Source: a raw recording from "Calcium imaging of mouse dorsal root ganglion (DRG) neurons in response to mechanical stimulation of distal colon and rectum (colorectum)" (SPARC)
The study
The authors record DRG neurons (T12 to S1) ex vivo, still connected to the colorectum, to map which colorectal afferents respond to mechanical and chemical stimuli and where they lie.

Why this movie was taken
It is one of many recordings in the collection, not chosen for what it shows, and may be uneventful. It shows the S1 ganglion of a female mouse (25.1 weeks, saline group). VGLUT2 sensory neurons express GCaMP6f (brighter when calcium rises); only a small share of a ganglion's neurons serve the colon. The stimulus, inferred from the file name, is probably graded colorectal distension (15 to 60 mmHg); onset times are not recorded. Top: widefield fluorescence, reduced in size. Bottom: same field, aligned, each spot's rise over baseline relative to its surroundings (black none, white 4%), lightly smoothed in space and time. This hides field-wide changes; focus shifts, movement or debris can also light it up, and rings or crescents during shifts are probably dust on the optics. 175 frames, one in 12 of 2100, so brief events can be missed. No time stamps (complete recordings last about 30 to 35 s); scale unknown.

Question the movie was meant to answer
Do any neurons in this ganglion change their calcium signal during the recording, and if so which and when?

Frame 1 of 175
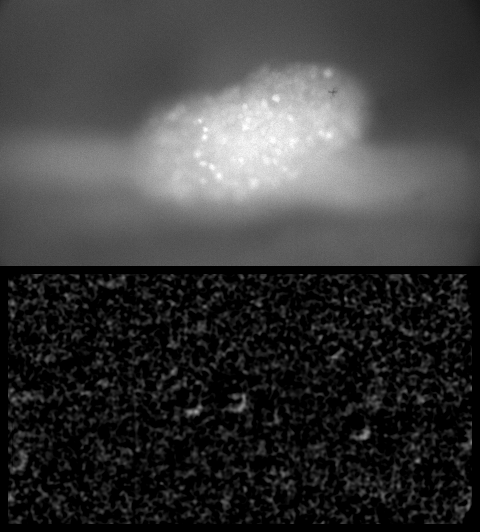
The S1 ganglion is a packed cluster of sensory cell bodies, sitting as an oval swelling on a nerve trunk that leaves it at both ends. Each neuron sends one axon branch to the periphery and another to the spinal cord, and a small share of them innervate the colorectum. When the gut wall stretches, mechanically gated channels in afferent endings depolarise them. The resulting spikes travel up the axon and can invade the soma, where voltage-gated calcium channels open and GCaMP6f in the VGLUT2 neurons brightens. Distension, if that is the stimulus here, should therefore pick out a few scattered somata, rising quickly and fading over a second or more as calcium is cleared.

For now the ganglion appears to be at rest. Dozens of somata stand out from a diffuse glow of out-of-focus neighbours, including a loose chain near one end, but steady brightness alone cannot separate high calcium from high GCaMP6f expression or sharper focus. The change map shows no convincing soma-shaped rise: its three clearest marks are crescents, one of them over the nerve beside the ganglion rather than among the cell bodies, so they probably reflect a slight shift of the tissue against dust on the optics. No neuron can yet be called a responder.

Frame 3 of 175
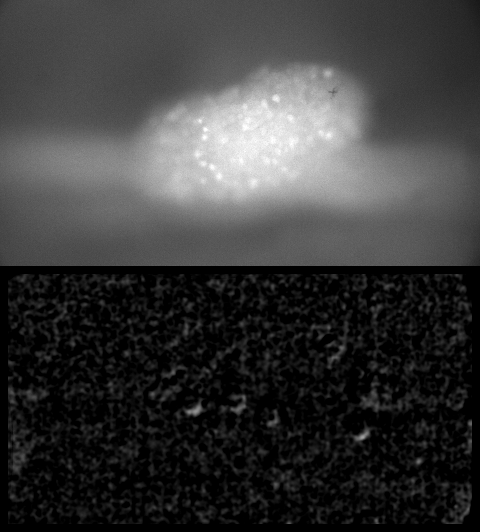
The ganglion's neurons stay quiet over this interval: the same somata stand out at the same relative brightness, including the loose chain near one end, and none shows a rounded rise of its own in the change map. The crescents seen at the start persist in place, joined by a fainter one of the same form over the ganglion, all with the bright edge on much the same side. Neurons firing independently would not brighten along one shared edge, so this pattern fits a small displacement of the tissue relative to fixed dust, and it supports the earlier reading.

Three sampled frames span only about half a second, so this says little about whether the colon is yet being stretched. Sparse firing could also go unseen, since one or two spikes may raise somatic calcium too little to clear the haze from out-of-focus neighbours.

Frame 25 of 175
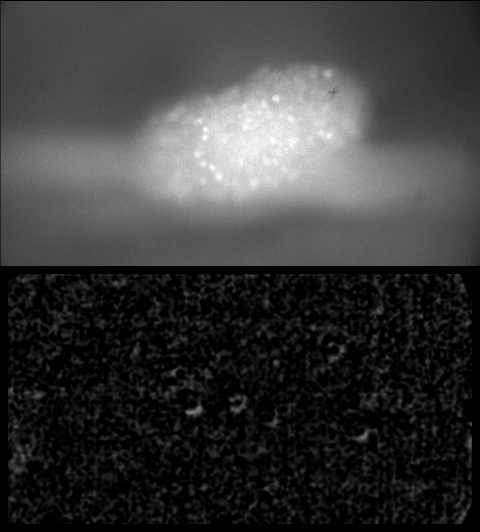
The ganglion's neurons remain at rest through roughly the first four to five seconds of the recording. The same somata, including the loose chain, keep their relative brightness, and none develops a rounded rise that outlasts the flicker between samples. Either the colon is not yet being stretched, or any afferents firing here add too little somatic calcium to show. Slow, ganglion-wide changes would also be hidden by this map.

The tissue itself lies almost perfectly still until the last sample, when it just begins to shift. Duration now adds to the case against the crescents being neurons. A GCaMP6f transient after a short burst usually fades within a second or so, whereas these marks hold their places and outlines throughout. Steady marks over motionless tissue fit dust, if the resting position simply differs from the one the map takes as its baseline. One arc lies between the dark speck and the bright soma near the ganglion's upper end, where no cell body fills in. The diffuse patch where the ganglion borders the nerve waxes and wanes without a soma's outline, so it is probably an edge effect.

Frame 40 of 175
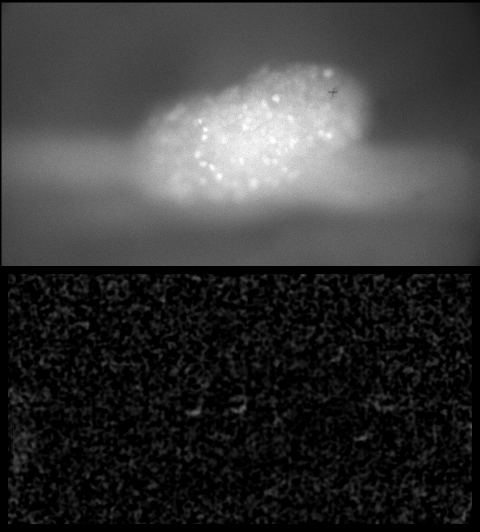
The ganglion's neurons stay quiet through about the first seven to eight seconds. The same somata, including the chain near one end, hold their relative brightness, and no rounded, soma-sized rise lasts from one sample to the next. If distension has begun, it has not yet driven any visible neuron hard enough to lift its calcium above the out-of-focus haze.

What does change is the tissue's position. After lying still for the first four to five seconds, the ganglion creeps away from its resting place in small stages, by about a third of the width of a bright soma. The crescents over the ganglion, the one over the nerve and the arc by the dark speck weaken over the same few seconds. Calcium clearance in separate neurons could also dim gradually, but it would not explain the same fading over nerve that lacks cell bodies. The marks fade because the tissue is nearing the position the map uses as its baseline, not because it is settling back to rest. A slow pull along the nerve, as when the attached colon begins to fill, could do this; drift could too. The faint patch at the ganglion–nerve border still comes and goes, with no soma outline.

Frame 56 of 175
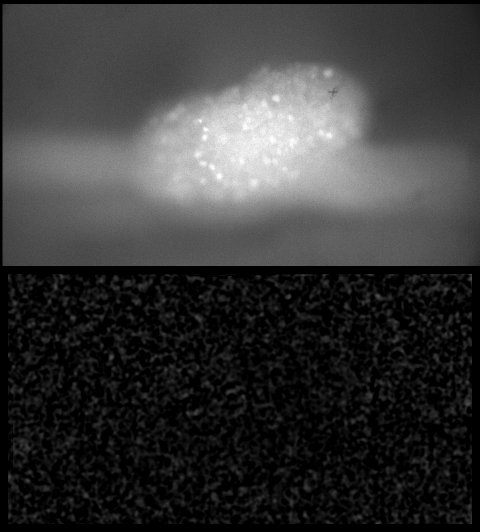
The ganglion's neurons still show no response at about ten seconds, but the tissue moves in a clear sequence. It holds the displacement it reached earlier, slips partly back toward rest within one sample, waits for a little over a second, then jumps past its earlier position as the interval ends. The crescents follow: faint while it is displaced, stronger when it slips back, and almost gone as it passes the position the map takes as baseline. Separate neurons would not rise and clear in step with nerve lacking cell bodies.

The first displacement lasted between four and five seconds. In related colon–ganglion recordings, distension is given as 5-second pressure steps (PMC6513768), so a first step pulling gently on the nerve is plausible. Drift or a bath disturbance would not so readily produce an abrupt release, though nothing here reports pressure directly.

Two compact, brief rises late in the interval look more soma-like, yet both lie beyond the ganglion's upper margin, and the inner one dims as the outer brightens, as a drifting particle would. Another brief spot lay beyond its lower margin. The brightest somata, including the chain, keep their relative brightness.

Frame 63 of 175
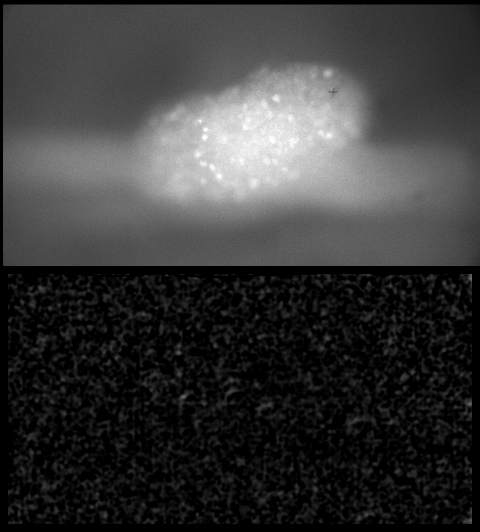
The ganglion's neurons still show no clear response at roughly eleven to twelve seconds, while the preparation is held further from rest than before. The displacement begun in the previous sample settles within about half a second at nearly twice the first one and then stays steady. A sudden pull that is then maintained fits a second, stronger stretch of the attached colon better than slow settling, though pressure itself is not shown.

The crescents return, but with their bright edges now on the opposite side of their earlier places, both over the ganglion and near its border with the nerve. A neuron's calcium can rise and fall, but its soma cannot change place relative to its neighbours. This reversal is therefore strong evidence that the marks are fixed dust with the tissue sliding beneath them.

The mark over the ganglion's left half ends as the most compact, and a slow calcium build-up during sustained firing could look similar. But it appears alongside the other arcs, stays on one edge rather than filling a soma, and no bright neuron in the raw view gains brightness there. A small spot that appears late lies just beyond the ganglion's upper margin, so it is unlikely to be a neuron. The chain of bright somata gives no sign of recruitment.

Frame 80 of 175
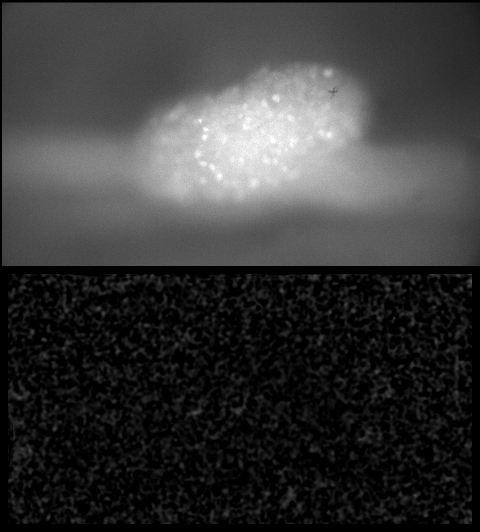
A small patch near the ganglion's upper end is the first possible neuronal response, though a tentative one. It lies inside the ganglion, beside the bright soma near the dark speck. It flickers briefly as a compact spot, disappears for a sample or two, then builds over somewhat less than a second, spreads, and is gone about half a second after its peak. The late phase would fit GCaMP6f after a short burst of spikes, with calcium entering the soma and then being cleared.

Against this, the patch is ragged, ends broader than one soma, and amounts to only about 1% over its surroundings; related work counts a transient when the signal climbs 3% within 0.2 s (PMC6513768). A dim or slightly deep neuron, blurred by overlying tissue, remains possible, but passing debris or local movement could look the same.

The thin arc beside it appears earlier and outlasts the peak, so it is probably movement. The other crescents persist on their new side through the patch's rise and fall, then nearly vanish together as the preparation slips about halfway back toward rest. That ends a displacement of four to five seconds, about as long as the first, so the movement is repeating. The chain of bright somata stays unchanged, so there is no sign of wider recruitment.

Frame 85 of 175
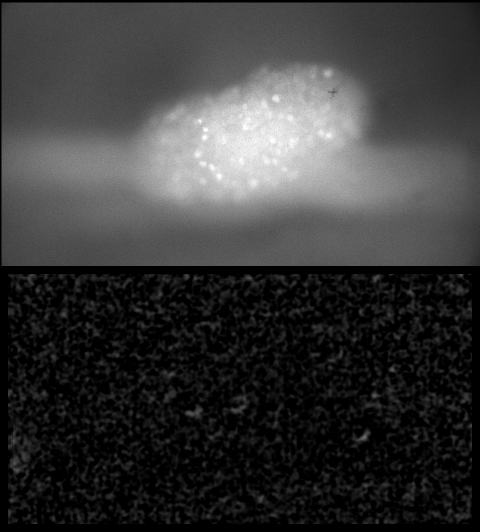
The ganglion's neurons show no new calcium response at roughly fifteen to sixteen seconds, while the preparation rests between displacements. It has slipped back to about the distance from rest that it held at the end of its first displacement, and stays there throughout. The pull has probably been released, though the tissue has not fully recovered its starting position.

The two crescents over the ganglion and the one over the nerve appear together within about 0.2 s and then hold almost steady, now on their original side again. A fast rise with a sustained plateau could come from neurons firing steadily. But the marks swap edges together, including over nerve that lacks cell bodies, so they again report movement. A faint arc at the dark speck fits this too.

The tentative patch near the ganglion's upper end does not recur in this interval. One crescent lies close to the chain of bright somata, yet those cells keep their relative brightness. The haze at the ganglion's margin with the nerve flickers without a soma's outline, so it is probably edge movement.

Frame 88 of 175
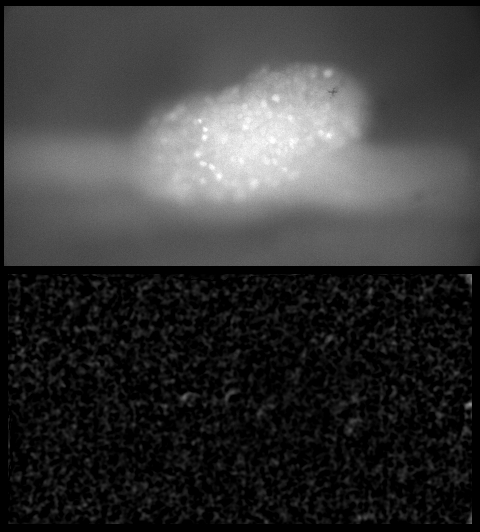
The ganglion's neurons still show no calcium response, but the preparation is abruptly displaced a third time. Within about 0.2 s at the end of the interval the tissue moves from its partly recovered position to one further from rest than either earlier displacement. The crescents over the ganglion and the adjoining nerve hold, almost vanish, then return with the two clearest arcs on the opposite side of their former places; the mark over the nerve returns as a fainter patch.

This repeats the earlier reversal, and all the marks shift by a similar amount in the same direction, so they are very probably dust displaced against the tissue rather than firing cells. A larger pull at each repeat would fit rising steps of colonic distension. A random bath disturbance would explain it less well, but nothing here reports the pressure.

A faint mark near the dark speck moves likewise and now lies over the bright soma there, where it could pass for a response. This calls for caution about the tentative patch seen earlier nearby. The chain of somata is unchanged.

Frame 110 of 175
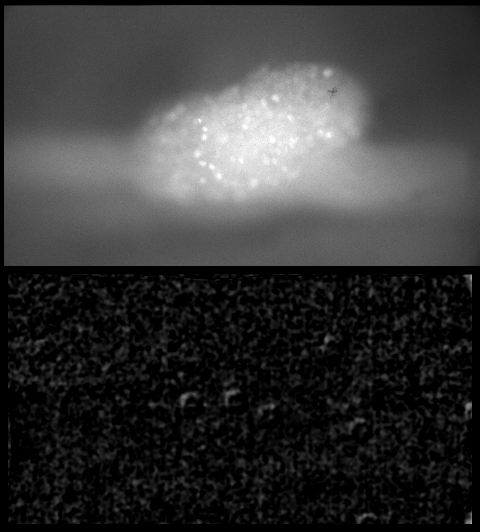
The ganglion's neurons still show no clear calcium response up to roughly 19 to 22 seconds, while the preparation is held in its third displacement. The tissue stays almost motionless throughout, about 2.3 times as far from rest as in the first displacement, and this plateau has already lasted about as long as the earlier ones. A maintained stretch of the attached colon would hold the nerve this way; slow settling would not start so sharply and then stop.

The tentative patch near the ganglion's upper end reappears faintly in the first half second, just after the tissue moved, and flickers once more a few seconds later. Recurrence at one place could mean a real, weakly firing cell. But it is ragged and weaker than before, and here it coincides with a movement, so shifting tissue at an uneven spot remains likelier.

The diffuse patch where the ganglion meets the nerve now shows as an arc like the others, and another lies below the nerve, where there are no cell bodies. That supports displaced dust over sustained firing. The mark on the bright soma near the dark speck varies between a spot, an arc and a streak without filling the cell, so it is probably an edge shift. The chain looks slightly crisper, as a focus change would make it, but no member stands out as newly active.

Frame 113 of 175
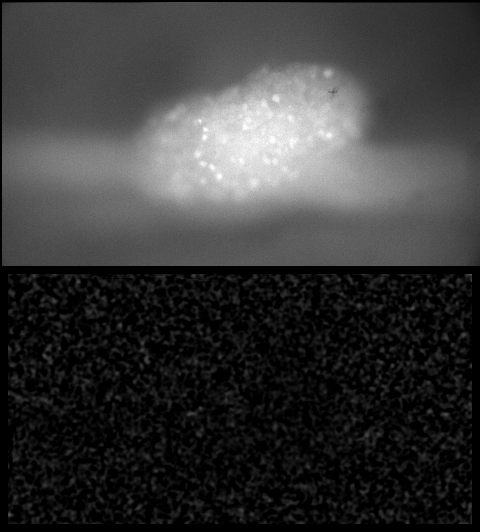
The ganglion's neurons still show no calcium response, and the preparation springs back, ending its third displacement after four to five seconds. Most of the return happens within about 0.2 s. The arcs over the ganglion, the nerve and the area below it hold, begin to weaken, and then vanish almost together. Calcium clearance in separate neurons would leave some somata fading later than others, and it would not erase marks where there are no cell bodies.

The mark on the bright soma near the dark speck goes with them, while the cell stays about as bright in the raw view. This supports the earlier reading of an edge shift rather than firing.

With the arcs gone, the map is about as clear as it has been, and no soma-shaped rise was hidden beneath them. Any neuron still strongly raised above its surroundings should show now, so sustained, strong firing is unlikely at this moment; weak or ganglion-wide changes remain possible. Sudden release of a pull from the colon, as at the end of a distension step, fits this return better than slow settling. The tissue again stops short of its original resting place.

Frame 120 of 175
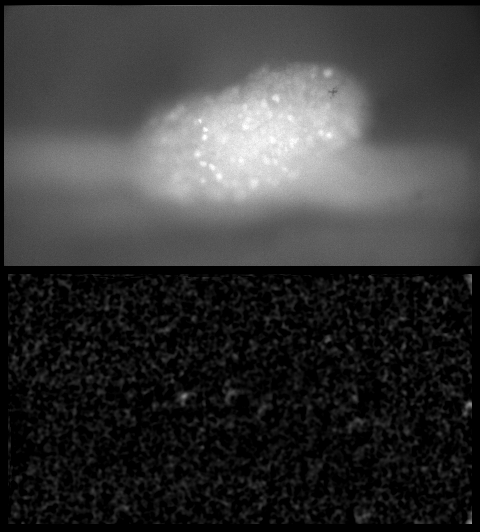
The ganglion's neurons still show no convincing calcium response at roughly 22 to 24 seconds, as a fourth displacement begins. After the last release the tissue rests for a little over a second, with faint arcs back on their original side over the ganglion and its border with the nerve. These vanish together as it moves, and within about 0.2 s they reappear on the other side. The pause is about as long as the one before the third displacement, so the timing looks imposed from outside, as a programmed series of distension steps would be.

The brightest new mark, beside the chain of somata, is compact enough to resemble a firing neuron. But it appears together with its displaced neighbours, is seen in only one sample so far, and matches no soma that brightens in the raw view. A fainter spot on the bright soma near the dark speck appears at the same moment and is probably another edge shift. Either would need to persist or decay independently of the movement to count as a response.

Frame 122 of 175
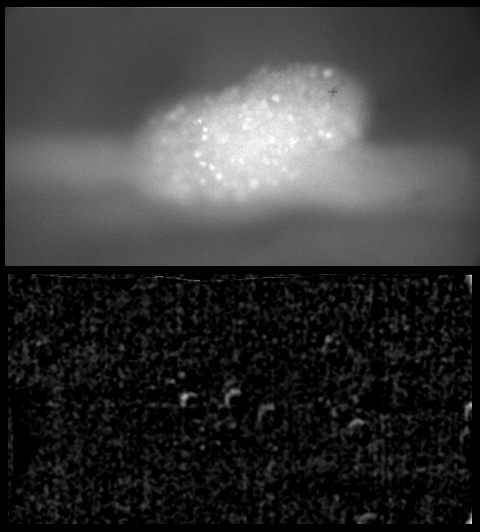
The ganglion's neurons still show no independent calcium response over these 0.4 seconds or so, while the preparation is pulled further from rest than at any earlier time. The mark beside the chain of somata, which could have been a firing neuron, persists but opens into an arc around a dark centre. A soma filling with calcium should brighten as a rounded body, so this is probably displaced dust. The arcs over the ganglion, at its border with the nerve and below the nerve sharpen alongside it, including where there are no cell bodies.

The small spot on the bright soma near the dark speck also persists. Faint specks appear near several other bright somata, including by the chain and at the ganglion's nearby margin. Weak simultaneous recruitment could do this, but the timing fits a slight shift or focus change at the bright cells' edges better, as none clearly brightens in the raw view.

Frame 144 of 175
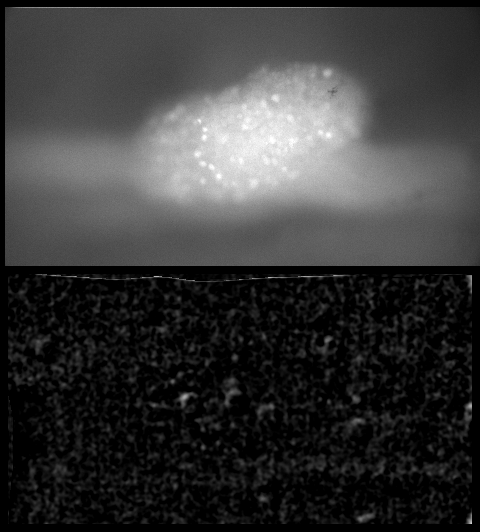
The ganglion's neurons still show no convincing calcium response up to roughly 25 to 29 seconds, while the preparation is held in its fourth and largest displacement, almost three times the first and about the width of one bright soma. The tissue and the arcs over the ganglion, its border with the nerve and the area below hold their places throughout. Each displacement has been larger than the last, which fits graded distension pulling harder on the nerve at each step; pressure itself is not shown.

The best candidate for a neuron is a small, rounded spot just inside the ganglion's margin, where it meets the nerve. It strengthens within about a second and stays strong to the end. Sustained firing during strong stretch might look like this. But a weaker mark stood there through the previous displacement too, no soma clearly brightens there in the raw view, and the steep brightness edge makes movement likelier. Several bright somata carry faint specks over the same period, as a small gain in sharpness would give them. The mark on the bright soma near the dark speck keeps switching between spot and arc without decaying like a transient. The chain shows no cell responding on its own.

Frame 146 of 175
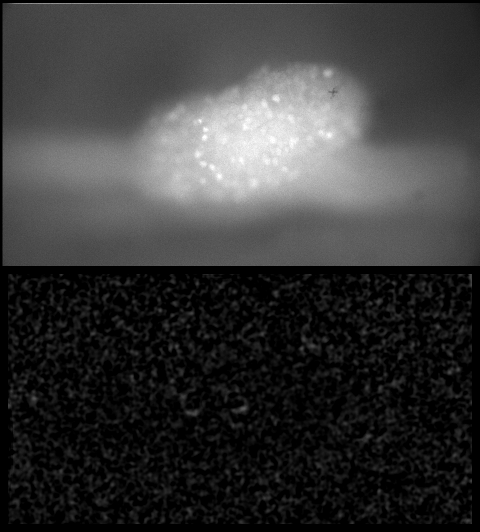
The ganglion's neurons still show no convincing calcium response as the preparation springs back at roughly 25 to 29 seconds, ending the fourth displacement after four to five seconds. Most of the return takes a single sample. The arcs over the ganglion weaken at once; by the next sample, about 0.2 s later, the two clearest are faint and lie on the opposite side of their former places. Calcium clearance could dim a soma but not move the signal across it, so this mirrors the earlier reversals.

The rounded spot just inside the ganglion's margin, the last candidate for a firing neuron, fades with the arcs and is lost in the noise. Calcium could also fall this fast after weak firing, but the shared timing makes an edge shift likelier. The tentative patch near the ganglion's upper end flickers faintly as the tissue moves, which again ties it to movement as much as to firing. The mark on the bright soma near the dark speck weakens too, while that cell and the chain keep their relative brightness. Release of a pull from the colon, as when a distension step ends, fits this abrupt return better than slow settling.

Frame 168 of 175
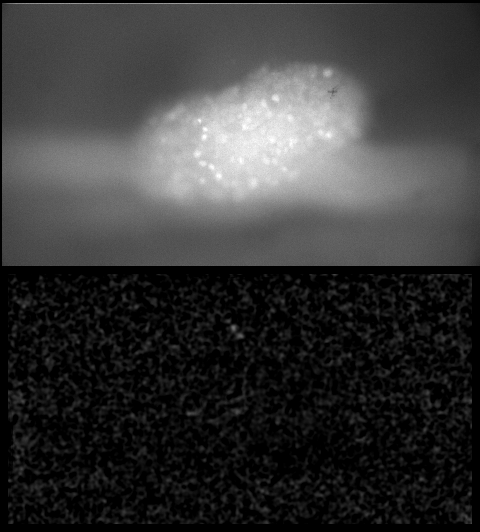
The ganglion's neurons remain without a visible calcium response for another four seconds or so, to roughly 29 to 33 seconds, and the preparation now stays still. No fifth displacement follows, although the earlier pauses lasted only a little over a second, so the series of pulls has probably ended. The tissue has not regained its starting place; it stays a little under half as far from it as at the largest displacement.

Only two weak arcs persist over the ganglion, including at the chain of somata, holding their places without building or decaying as a transient would. No soma-shaped rise appears, so strong firing is unlikely here, including any discharge outlasting a stretch, though weak or ganglion-wide changes remain possible.

A bright compact spot, at times paired, appears at the end and looks soma-like. But it lies just beyond the ganglion's upper margin and moves steadily outward from sample to sample, so it is drifting debris and not a cell. At the ganglion–nerve border only a faint, ragged haze still flickers; the rounded spot there does not return, and neither does the mark on the bright soma near the dark speck, consistent with their link to the displacement.

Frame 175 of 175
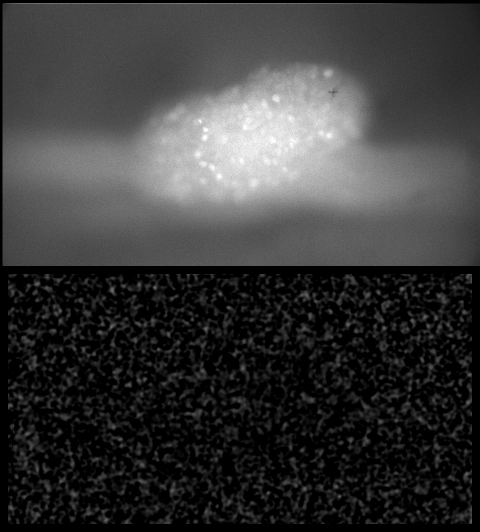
The ganglion's neurons end the recording as they began, with no convincing calcium response. Over this last second or so the chain and other bright somata keep their relative brightness. The two weak arcs over the ganglion fade and are lost in noise by the final sample, where the grain strengthens everywhere, including where there are no cells, so it is not activity. The pair of spots beyond the upper margin continues outward and dims within a sample or two, as drifting debris would.

Across the recording, no neuron can be confirmed as a responder. The small patch near the upper end, strongest at roughly 12 to 15 seconds, stays doubtful: it returned faintly later, mostly when the tissue moved. The clearest change was a series of four displacements, each held for four to five seconds and each larger than the last, as four rising steps of colonic distension would produce. If so, the stretch reached the nerve without visibly recruiting these cells. That would not be surprising, since in related mouse recordings only about 8% of the colorectal afferents found were in S1 (PMC6513768). Responding cells may also lie out of focus, and weak or brief calcium changes could have escaped. The ganglion as a whole dims by about 1% and shows no shared rise.

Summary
The S1 ganglion holds the cell bodies of sensory neurons, a few of which innervate the colorectum. Stretch opens mechanically gated channels in their endings; spikes that reach the soma admit calcium through voltage-gated channels, brightening GCaMP6f. Over about 30 to 35 s, no neuron gave a convincing rise. The same scattered somata, including a chain near one end, kept their relative brightness throughout.

The tissue itself moved in a regular pattern. It lay still for the first 24 samples (four to five seconds), then was displaced four times, at about frames 25 to 47, 56 to 79, 88 to 112 and 120 to 144. The first displacement built up gradually; the later ones began and ended abruptly. Each lasted four to five seconds, with pauses of a little over a second, and each was larger than the last (ratios about 1 : 1.8 : 2.3 : 2.9). Between them the tissue went only partly back. The crescents in the change map followed, swapping sides at each larger displacement and appearing over nerve without cell bodies, so they are very probably dust rather than firing neurons.

Related recordings used distension steps of 15, 30, 45 and 60 mmHg, 5 s each (PMC6513768). Two other recordings of this ganglion show the same four displacements. The movement is therefore probably the imprint of graded distension, although no pressure was recorded.

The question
No neuron can be confirmed as changing its calcium signal. The movie argues against strong responses in visible, in-focus neurons: a simulated local rise of 2 to 3%, decaying over about a second, would have stood out in most somata, while a 1% rise would not. Brief events between samples, out-of-focus cells and weak responses remain possible. Frames 56 and 113 are the most useful, because the movement marks are nearly gone and no soma-shaped rise remains; frames 1, 75, 85 and 122 show the marks swapping sides. The best candidate is a ragged patch near the ganglion's upper end, about 1% over its surroundings, at frames 67 to 77 (roughly 12 to 15 s). It recurred faintly at frames 89 to 91, 102 to 103 and 145 to 146, two of these times during a movement, and matched no brightening soma. If the displacements mark distension, visible S1 neurons did not clearly respond to any step. This is not unexpected, as only 8.3% of the colorectal afferents found in related work were in S1 (PMC6513768).

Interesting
1. The ganglion's position seems to report the stimulus. Four rising, held displacements suggest that the filling colon pulls on the nerve. I am confident of the pattern and fairly confident of the cause. Test it by recording pressure alongside, and by repeating with the nerve pinned. If it holds, stimulus onsets missing from such recordings could be recovered from the movement.

2. Movement can mimic recruitment. Bright somata became slightly sharper with each displacement here, but less sharp in another recording of the same ganglion, as expected if the tissue moves toward focus in one case and away in the other. Sustained specks on bright somata during the largest step should therefore not be scored as responses. I am fairly confident; a co-expressed calcium-insensitive fluorophore would separate the two.

3. The visible neurons appear quiet, with no clear spontaneous transients, yet another recording of this ganglion shows one soma brightening twice for several seconds. The ganglion thus holds at least one cell able to respond, perhaps in a different focal plane. I am moderately sure that strong firing was absent in the plane seen here. Stepping the focus during repeated distension, or stimulating the nerve at the end, would show how many cells are missed.

